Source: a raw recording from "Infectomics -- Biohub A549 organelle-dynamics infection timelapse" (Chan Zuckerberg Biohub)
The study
Live A549 human lung adenocarcinoma cells carrying fluorescent reporters are filmed in 3D over time on Mantis, a combined label-free and light-sheet microscope, under three conditions: uninfected, dengue virus (MOI 5) and Zika virus (MOI 5). With this marker, 81 fields were filmed per condition, one well each.

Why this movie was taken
It is one field of the Zika well in this systematic collection, not chosen for what it shows. Left panel: fluorescence, green = CAAX-mScarlet (plasma membrane), magenta = H2B-IFP (nucleus). Right panel: label-free phase of the same field, a single plane. No channel reports which cells are infected. 11 frames, 120 min apart, from 5 h to 25 h after infection (taking the archive's 'hours post perturbation' as the first frame); 0.260 µm per pixel. Fluorescence is a projection that may not span the full cell depth, shown with gamma 0.7 and fixed contrast; the brightest parts can saturate. Bleaching, drift and focus are uncorrected. Movements or events shorter than 2 h can be missed, and fields of one well may overlap.

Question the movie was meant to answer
How, if at all, do cell shape, plasma membrane, nuclei and cell number change between 5 h and 25 h in a culture given Zika virus, for comparison with the uninfected and dengue wells?

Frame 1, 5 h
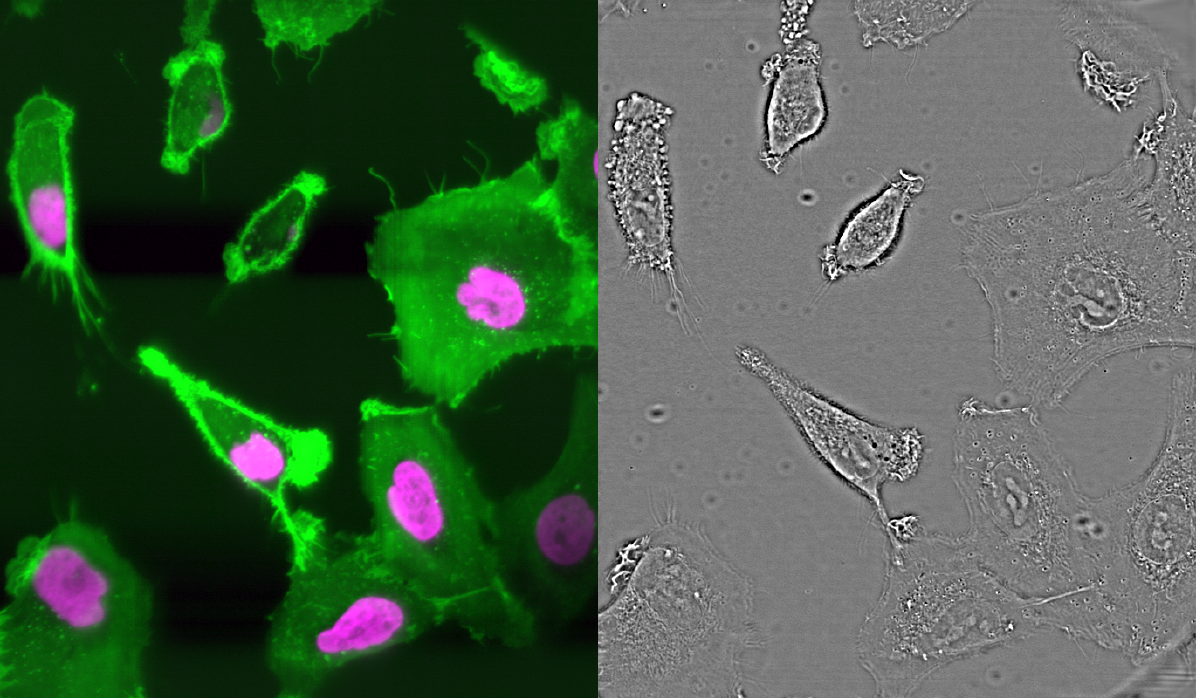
These are A549 lung adenocarcinoma cells, epithelial-derived and motile when sparse. CAAX-mScarlet is held by a lipid anchor in the inner leaflet of the plasma membrane, so it brightens where membrane is folded, stacked or seen edge-on. H2B-IFP is built into chromatin and reports nuclear shape and mitotic condensation. Normally these cells spread on integrin adhesions, push out actin-driven ruffles, retract their rears and divide about once a day. Zika virus enters by endocytosis and replicates on remodelled ER membranes. In other work, visible damage usually comes well after entry, so 5 h is probably early, and nothing here shows which cells are infected.

The culture is sparse and already mixed in shape. Broad, thin cells are well spread, with short filopodia at their free edges and nucleoli visible in phase. Others are narrow and thicker, with membrane concentrated at their margins. The spindle cell in the close-up carries a dense ruffle beside its nucleus and a thin process reaching a spread neighbour, while the elongated cell above it trails fibres that look like retraction fibres, suggesting recent withdrawal or migration. Nuclei are in interphase, some lobed, with no mitotic figures. Two compact cells have only faint H2B, perhaps from low reporter expression. This variety is the baseline, not evidence of infection.

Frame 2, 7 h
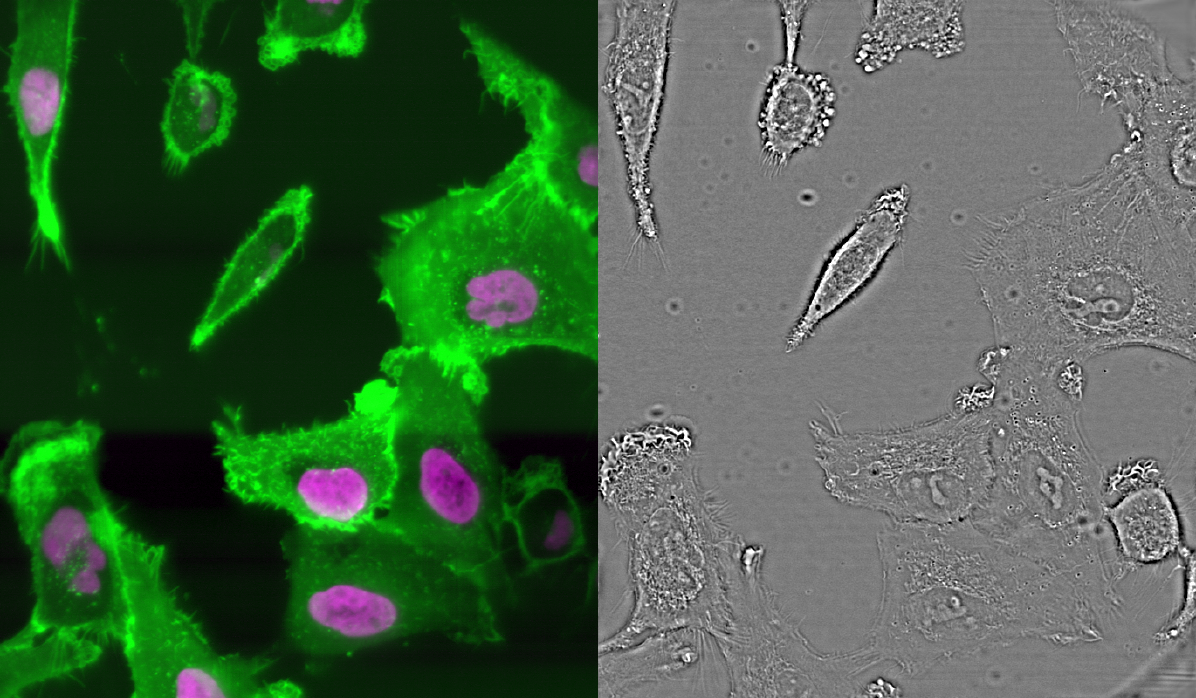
The cells are mainly migrating and respreading, which they do by remaking adhesions and cortical actin. The spindle cell has shortened its long process, probably by releasing adhesions there, and flattened against its neighbours. Its nucleus now covers a larger area, as expected when a spreading cell flattens it, and its membrane carries many short protrusions and a still-dense ruffle. The elongated cell has moved about two nuclear lengths away from its former trailing fibres, drawing out a narrow tail and leaving membrane specks in its path, which supports the earlier reading of retraction fibres.

Of the two faint-H2B cells, one has stretched into a spindle while the other has rounded up with a knobbly edge, so the compact form is not fixed. At lower left, a cell now shows a broad ruffle and another has entered beside it. On the right, a compact, weakly labelled cell sits where a spread one lay; contraction or replacement could explain this. There are no mitotic figures, and nothing is specific to Zika.

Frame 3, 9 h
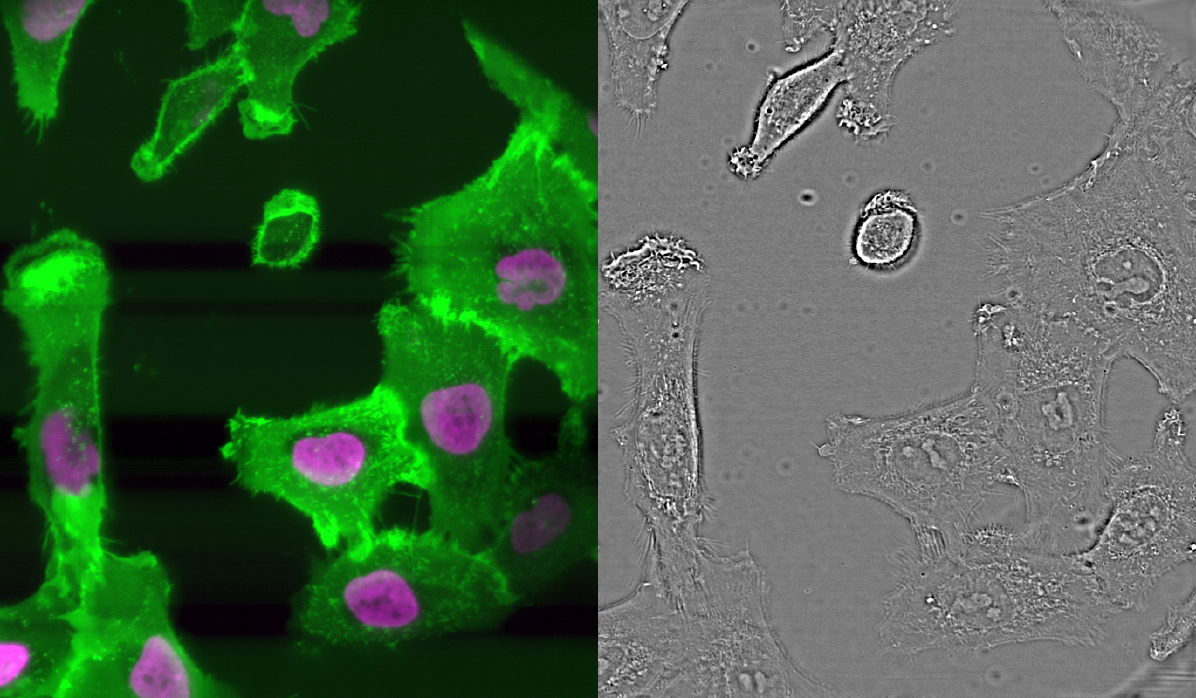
Persistent, polarized migration dominates this interval. The lower-left cell has pushed its ruffled front about two nuclear lengths into open space while its nucleus followed by about one, stretching the cell into a column with a membrane-rich rear still attached to its neighbours. Probably Arp2/3-driven actin extends the front while myosin pulls the nucleus along. Its lobed nucleus is now more compact, with CAAX puncta, perhaps endosomes or Golgi, clustered at its dent. The elongated cell above has drawn in its tail and is leaving the field.

The two faint-H2B cells appear to have swapped shapes: the spindle has contracted into a compact cell with a ruffled cap, and the rounded one has stretched out to touch a neighbour. On the right, the compact cell has probably respread, favouring contraction over replacement at 7 h. Such rounding therefore looks reversible, not like death. The central cell has pulled partly away from its lower neighbour, leaving short footlike contacts. No mitosis is visible, and nothing separates this from ordinary A549 motility.

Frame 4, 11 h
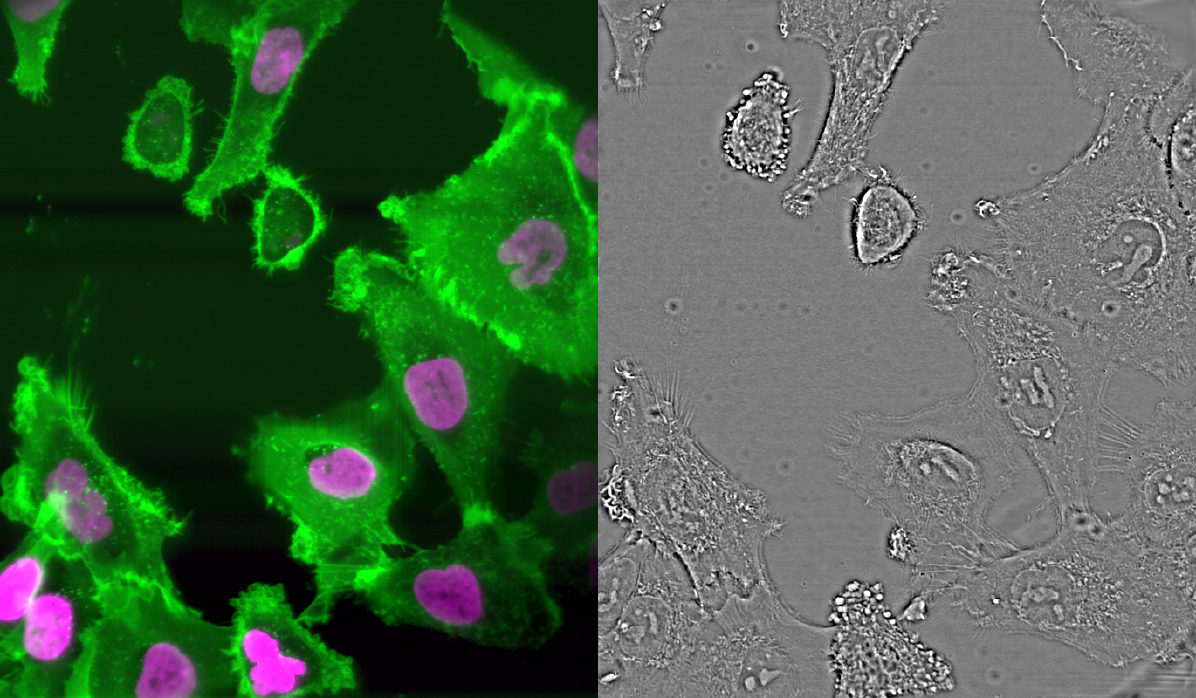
Migration is turning over rather than persisting, which qualifies my 9 h note: the lower-left column cell has given up its front, leaving retraction fibres and membrane specks where the front had been. It is now broader, with ruffles on both flanks and its lobed nucleus moved back toward its neighbours, probably because front adhesions failed and Rac-driven protrusion shifted sideways. The cell to the right of the centre has become polarized, with a ruffled tip and narrow tail, while its neighbour has spread a thin lamella. A CAAX-poor pocket beside that neighbour's nucleus could be a vacuole or crowded organelles.

The stretched faint-H2B cell has contracted again, now with a knobbly surface. At the lower-left edge, two bright nuclei abut where one was visible; division or arrival would both fit. A newly visible cell at the bottom has a bright, lobed nucleus and bubble-like blebs. Early death, post-mitotic respreading or bleb-based movement could explain it, and infection status remains unknown.

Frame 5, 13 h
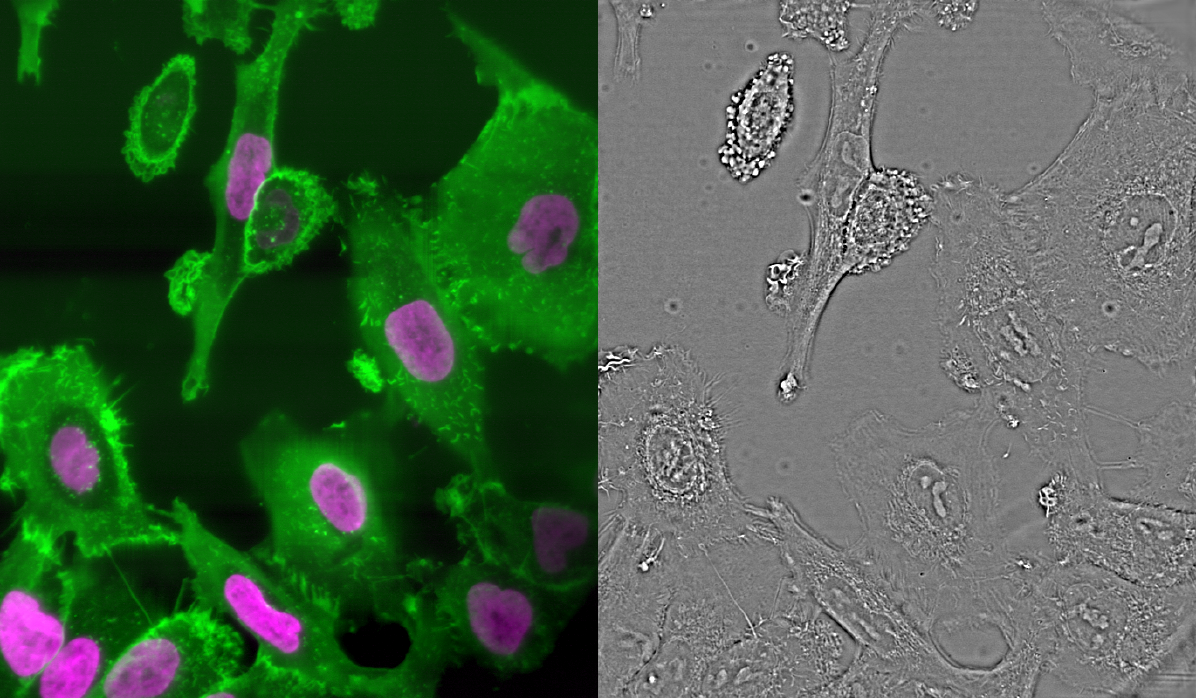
Respreading dominates this interval, and it weakens early death as a reading of the blebbing cell at the bottom. That cell is probably now the spindle whose tip touches the lower-left cell: its bright nucleus is smooth and elongated, and the blebs are gone, as if the cortex had reattached and adhesions had formed. Whether it had just divided remains open.

The lower-left cell has pushed its front out again, this time as a broad sheet, and its nucleus has moved forward and become a compact oval ringed by CAAX puncta. A different cell from the elongated one that left on the left has been coming down from the top since 9 h. It keeps its heading, its nucleus travelling about 30 µm, a little over one nuclear length, past a faint-H2B cell it now touches, behind a long, narrow leading process. The large right-hand cell has lost much of its thick marginal ruffling, suggesting quieter edge protrusion.

The CAAX-poor pocket beside the central nucleus has disappeared, so it was transient. No mitotic figures or clear death are visible, and nothing points specifically to Zika.

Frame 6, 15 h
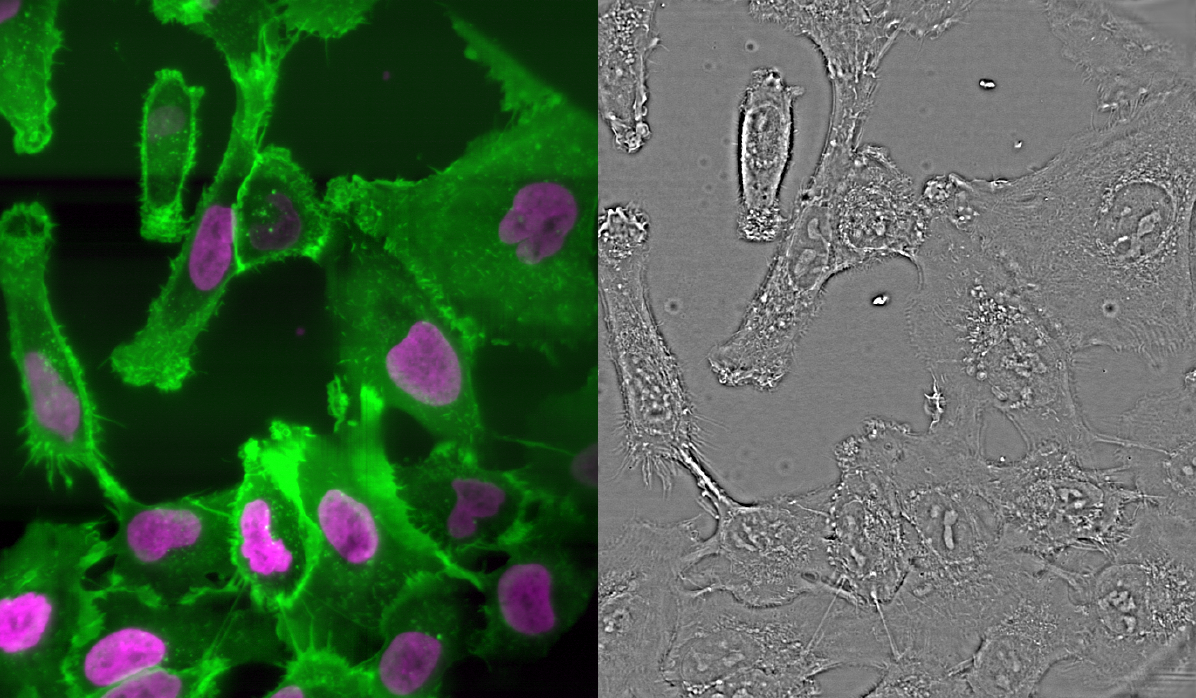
The cells are repolarizing and closing ranks. The lower-left cell has probably collapsed its broad sheet into a column, with a ruffled tip in open space, a thin rear tether and a fringe of retraction fibres. Its nucleus has moved away from the group and become longer and paler. A second nucleus lies at the tether's end; a neighbour moving in is likelier than division, since both nuclei look interphase, but a missed mitosis cannot be excluded.

The bright-nucleus spindle has probably shortened and moved against the central cell, where dense CAAX suggests stacked ruffles or overlapping membrane. Its smooth nucleus is now deeply notched, with CAAX puncta at the dent, as expected if reduced stretch lets the envelope fold around a centrosomal compartment.

The upper cell's narrow process has become a broad, ruffled front with its nucleus following, and the isolated faint-H2B cell has exchanged its knobbly surface for a smoother column. In phase, vesicles beside the nucleus right of centre look more conspicuous; lysosomes, lipid droplets or early vacuolation could explain them. No clear death is visible.

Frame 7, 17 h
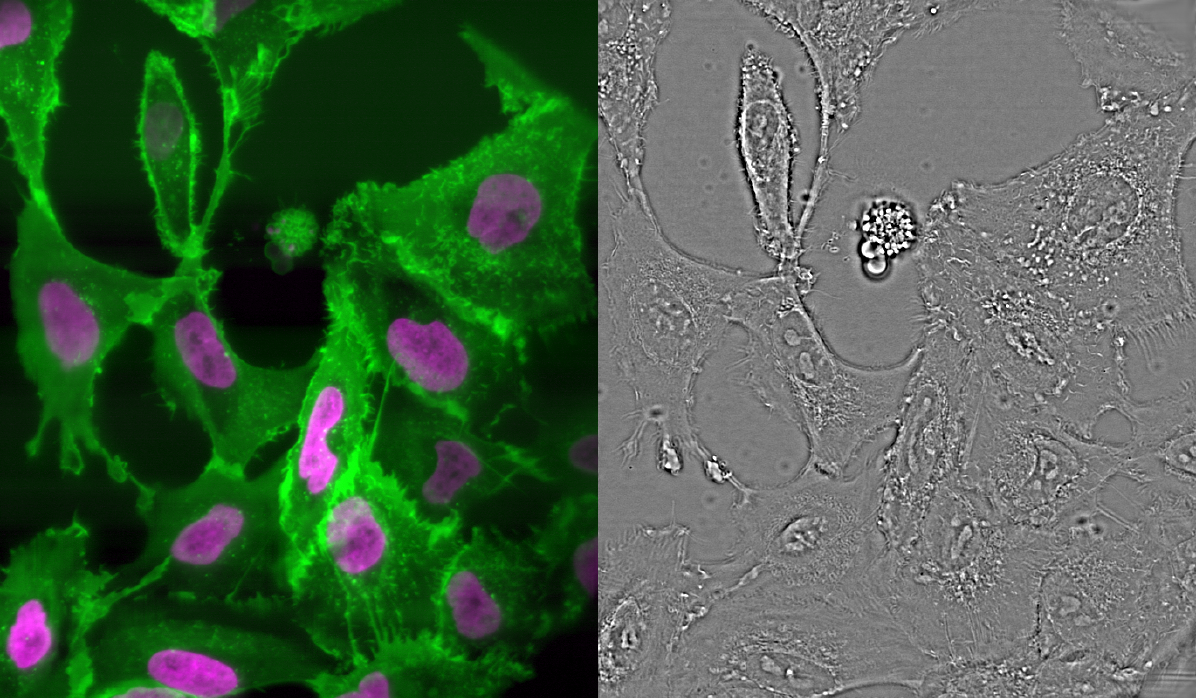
One cell has very probably died here, the first clear death in this field. The faint-H2B cell that touched the upper migrating cell is gone, and beside its former place lies a shrunken, detached, granular body with smooth blisters and only small H2B specks. Those features fit apoptosis, in which caspases cleave the cytoskeleton and chromatin and the cortex blebs; the blisters could mean secondary swelling. Debris drifting in is less likely. Zika, imaging stress or background death could be responsible, and one death cannot separate them.

The survivors are closing the gap. The upper cell has advanced and spread into a thin sheet bridging the lower-left and central cells. The lower-left cell has flattened, with a broader, smoother nucleus, while its rear splits into retracting tails and its tether becomes beaded. The bright-nucleus cell has moved up along its neighbours, its nucleus stretched but still dented around CAAX puncta. The isolated faint-H2B cell has lengthened into a spindle, so it remains adherent.

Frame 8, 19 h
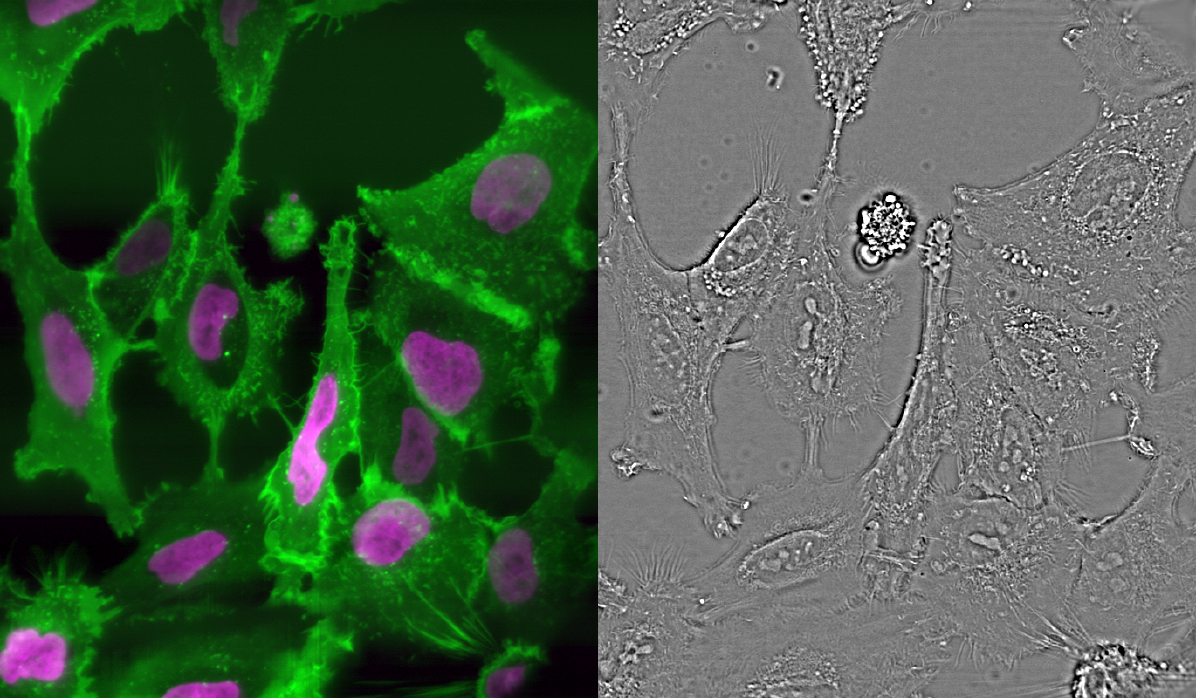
The cells are trading contacts, and the closing of the gap I described at 17 h has partly reversed. The bridging cell has drawn back its sheet from the bright-nucleus cell and now carries short ruffles or microvilli around a CAAX-poor centre. Its nucleus has become kidney-shaped around a few CAAX puncta, probably as spreading tension fell.

The isolated faint-H2B cell has migrated into the space between this cell and the lower-left one, trailing a fan of retraction fibres. Its nucleus is broader and paler, as expected from flattening, so faint H2B does not mark a cell about to die.

The bright-nucleus cell has narrowed into a column with a ruffled tip, its nucleus stretched and waisted. The lower-left cell has lost its beaded tether and drawn in its rear tails.

The probable corpse persists with fewer blisters. A compact, granular cell at lower right trails fibres; contraction, early death or premitotic rounding could explain it. Nothing points specifically to Zika.

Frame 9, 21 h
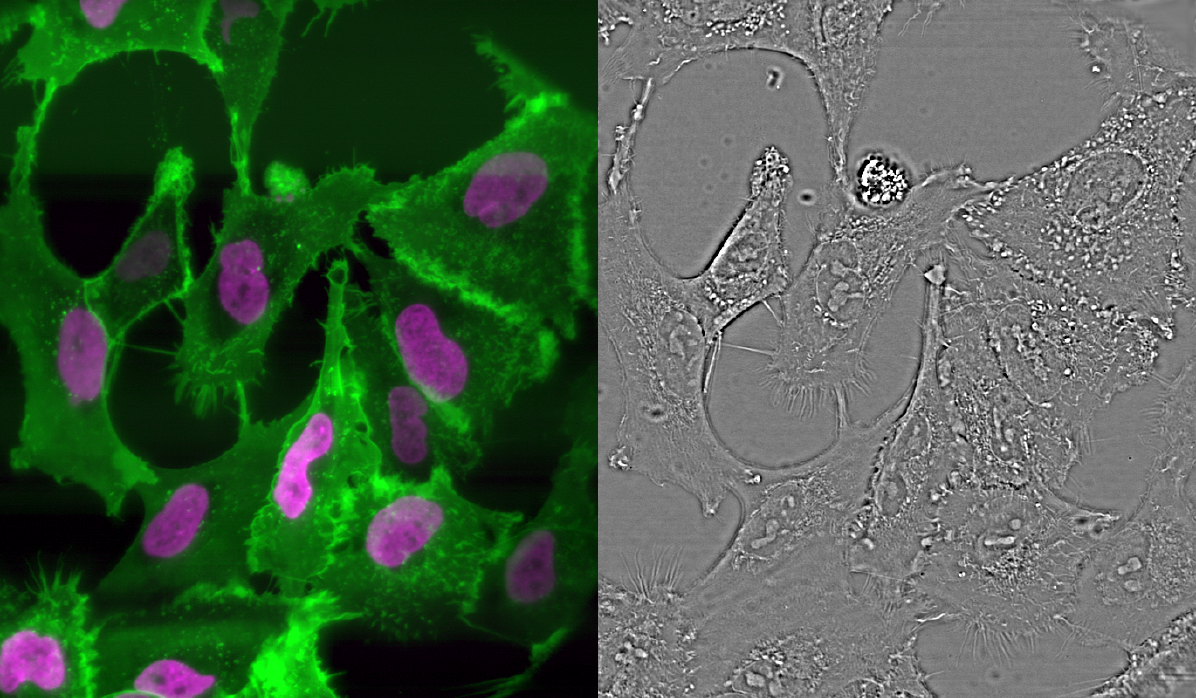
The bridging cell has repolarized and is closing a different gap. It has extended a broad arm to the large upper-right cell, pulled its nucleus that way, and left a fringe of probable retraction fibres behind. Its CAAX-poor centre has gone, so like the 11 h pocket it was transient rather than progressive vacuolation.

The bright-nucleus cell has shortened its column and spread a ruffled lamella from the opposite end, probably as protrusion shifted there; its nucleus stays waisted. The faint-H2B cell has replaced its fan of fibres with a ruffled, membrane-rich tip, and the top cells have flattened into an arch.

The corpse is rounder and denser, without its blisters, and lies against living neighbours; engulfment is not evident. Where the compact lower-right cell lay, a thick granular cell now stretches along the corner on trailing fibres. It has probably respread, which favours contraction over early death, though its nucleus is out of view. Vesicles now crowd beside the upper-right cell's nucleus and along its edges, and its right-of-centre neighbour also looks more granular; focus could contribute. No mitosis or second clear death is visible.

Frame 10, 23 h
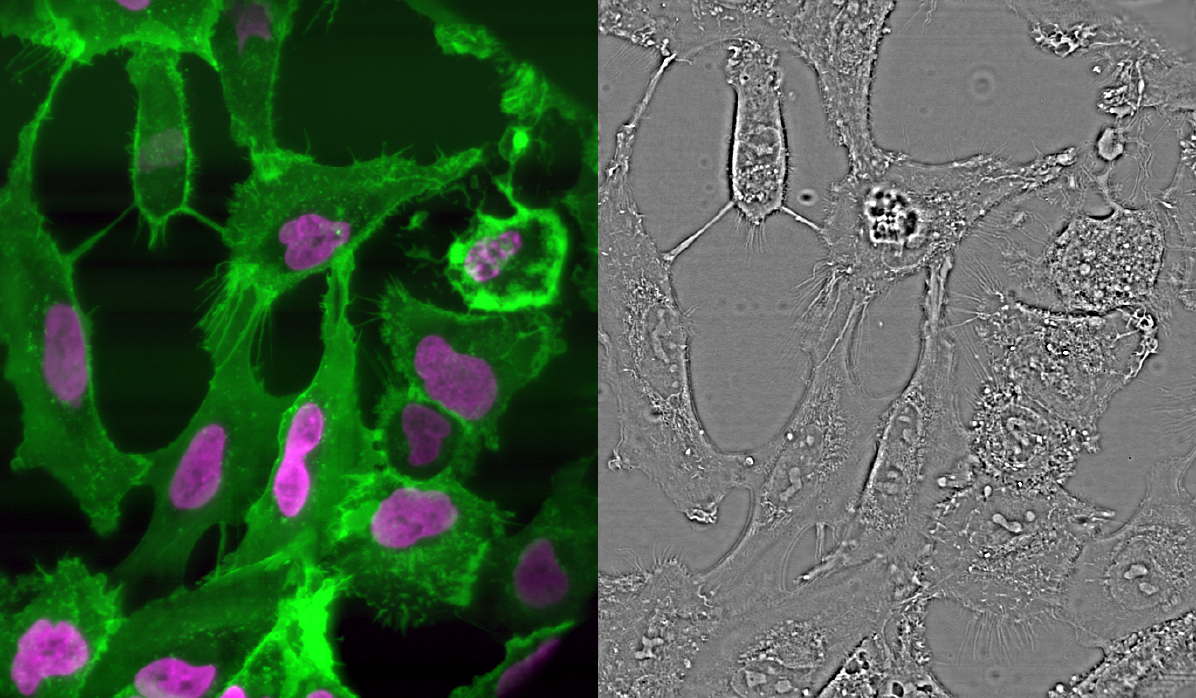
The large upper-right cell has collapsed, probably beginning to die. Its broad sheet has shrunk into a compact body with thick, folded CAAX membrane, leaving fibres and membrane fragments across its former footprint. Its nucleus has shrunk from about 300 to 100 µm², with H2B bunched around dark pits, and phase shows a cytoplasm packed with vesicles. Vesicles alone may not decide this fate, because the right-of-centre neighbour is also coarsely granular yet stays spread. In other work Zika can cause ER-derived vacuolation and death [PMC6971992], but stress or another death pathway would also fit, prophase is less likely, and rounded cells here have recovered before.

At the bottom edge a cell coming into view holds several sharply bounded vacuoles, some about 5 µm across and much larger than those vesicles, so a second cell may be in trouble.

The corpse now overlies the bridging cell beside its nucleus and has lost its visible CAAX signal. Engulfment has become plausible, though it may simply rest on top, above the fluorescence projection. The bridging cell's nucleus is more deeply lobed.

The faint-H2B cell has migrated to the top cells, drawing out two thin rear tethers, so motility persists alongside the damage.

